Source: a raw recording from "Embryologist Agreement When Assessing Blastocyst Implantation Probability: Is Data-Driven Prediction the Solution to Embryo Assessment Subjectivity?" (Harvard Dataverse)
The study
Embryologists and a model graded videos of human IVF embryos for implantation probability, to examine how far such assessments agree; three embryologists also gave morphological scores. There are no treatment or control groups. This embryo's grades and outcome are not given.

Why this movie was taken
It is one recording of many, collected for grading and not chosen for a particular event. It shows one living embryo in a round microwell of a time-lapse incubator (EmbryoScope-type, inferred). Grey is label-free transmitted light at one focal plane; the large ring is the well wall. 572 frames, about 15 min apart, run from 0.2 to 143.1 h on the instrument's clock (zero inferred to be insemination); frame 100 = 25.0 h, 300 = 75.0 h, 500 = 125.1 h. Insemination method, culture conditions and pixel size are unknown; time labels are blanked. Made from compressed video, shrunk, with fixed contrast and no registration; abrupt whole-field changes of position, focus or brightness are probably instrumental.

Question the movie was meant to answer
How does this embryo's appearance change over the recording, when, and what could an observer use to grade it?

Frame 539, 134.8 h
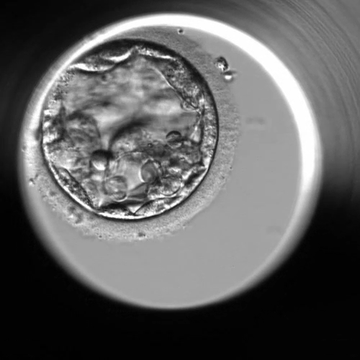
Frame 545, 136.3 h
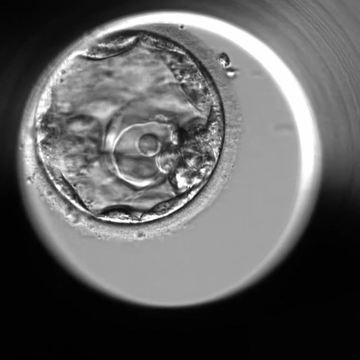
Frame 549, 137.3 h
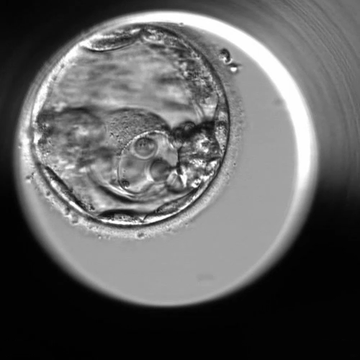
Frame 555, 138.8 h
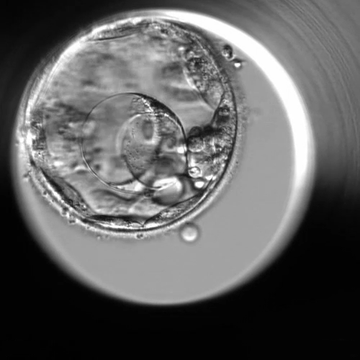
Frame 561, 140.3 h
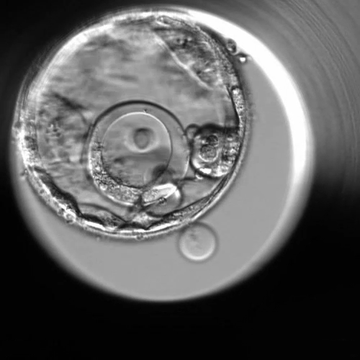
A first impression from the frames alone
A small sphere stays inside a thin-walled compartment that is capped by granular cytoplasm: possible cell-in-cell engulfment. At 136.3, 137.3, 138.6, 138.8 and 140.3 h a small round body with its own rim lies within the profile of the inner ring, although the ring rounds up, becomes lens-shaped and turns relative to the granular cap. A second body is there at 137.3 h. A free particle that merely overlapped the ring should drift out of its outline as the lumen widens. Moving with the ring suggests that the body is enclosed. The notes explain the ring as a vacuolated excluded cell but not its contents. One reading (inference) is a cell that has engulfed a fragment or neighbour into a swollen phagosome-like vacuole, or entosis. In other vertebrate embryos epithelial cells are known to clear dying cells by phagocytosis. A nucleus bulging into a vacuole, or chance overlap, could look similar.

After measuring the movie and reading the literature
Disc in a swollen cell: engulfment not shown
In one human blastocyst a small round body lies within the outline of a swollen, dying-looking cell in many frames, but flat single-plane pictures cannot tell whether it is inside, and the cell's own nucleus or simple overlap explains it at least as well as one cell swallowing another.

The tests that would settle this cannot be run: one focal plane gives no depth, and no DNA or membrane is labelled. What follows concerns one event in one embryo.

Late in the recording a thin-walled swollen body lies in the blastocoel beside a clump of excluded cells. A small rimmed disc, A, lies within its inner ring. A is clear in 8 frames (545-549, 561, 564, 565), scoring 40-51; only 2% of 42 placements on textured background reach 40. It is inside the ring in all five frames where a ring was fitted. A second disc of similar size, B, persists at 548-561, though its scores often overlap the textured background and it rests on continuity by eye.

The claim that A stays enclosed is not secured. In 4 of 4 skipped frames (550-553) A lies 10-18 px outside the sharply focused compartment, while B stays inside in 5 of 5 measured frames; this survives jitter of the hand-drawn outline. Against reading that as an escape, a faint blurred edge persists on the far side of A at 551-553, near the earlier rim. A could therefore still be within the ring, with another membrane crossing in front. At 554-555 A is distorted where outlines cross, at 556-560 it is not securely found, and the disc at 561 may be a different one.

Projection alone could give the nested look. My preferred reading, about 65%, is one or two swollen excluded cells without engulfment, the discs being their nuclei or overlapping bodies. Similar disc sizes near the pronuclear range, internal dots and granules dispersing at 559-566 favour it; A's wandering and smooth rim, and one poor pronuclear fit, do not. Engulfment is possible, about 10%: entry was not seen, nor was degradation.

Among three other embryos, on sampled frames, none shows a persistent disc in a swollen ring. One has a ballooning sphere with one-sided granules, and one briefly shows a blurred round cell with an inner disc, as a cell with its nucleus would look.

The dataset record does not mention the phenomenon; the source paper was not available. The nearest opened work, PMC8085119 in mouse, already describes engulfment of dying blastocyst cells, and secondary necrosis of those that escape into cavities. Excluded and vacuolated human cells are also known (PMC5575028, PMC9627164). What is left is a label-free time course of a ballooning cell in one embryo, cause untested. I score it low.

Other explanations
1. Fragment or vesicle passing in front of or behind the cell, about 25% (counted within the 65%). For: free spheres in this lumen at 542 and 551-553, vesicles in JGCP_396. Against: A and B remain near the swollen body.
2. Inclusions or separate fluid vacuoles made within one cell, without engulfment, about 20%. For: compartment border between A and B at 552-553; a faint outer rim may surround A. Against: no membrane history.
3. Engulfment or entosis, about 10%. For: A within the ring in 5 of 5 fitted frames; B within the compartment in 5 of 5 measured; a possible outer rim still around A; blastocyst-cell phagocytosis is documented in mouse. Against: entry never seen; A outside the sharp compartment in 4 of 4 frames; no degradation seen; the supposed host itself appears to lyse.
4. Artefact: repeated frames excluded. Projection and focus are NOT excluded and could by themselves produce the nested look.

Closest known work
Nearest, PMC8085119 (opened passages): mouse blastocysts; over 20% of apoptotic cells engulfed by neighbours, not over 10% extruded into cavities, where cells escape phagocytosis and usually undergo secondary necrosis; cites phagocytosis observations in human blastocysts. Same: fate of dying blastocyst cells. Different: fixed, labelled, mouse. Left as new: only a label-free time course in one human embryo, with the mechanism untested.
PMC5575028 (opened passages): excluded, genome-depleted cells of human blastocysts. Different: outer surface, no swelling or nested disc.
PMC9627164 (opened passages): vacuolated day 3-4 blastomeres, often rejected at compaction. Different: earlier stage.
PMC7539487, PMC10310642, PMC13522565 (openings only, not opened): expelled cells/debris in human blastocysts; apoptotic-cell clearance by zebrafish epithelium.

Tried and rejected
My first conclusion that leaving the outline refutes enclosure: withdrawn after a check found a faint edge beyond A. My first statement that XEIC_820 shows nothing: corrected after checks. Empty-lumen null alone: too lenient, replaced by a textured null. Circular ring fits: rough because the compartment is not circular. Back-tracing to 537-544 and following A through 556-560: failed. Searches for entosis or engulfment in human embryos: no direct match.

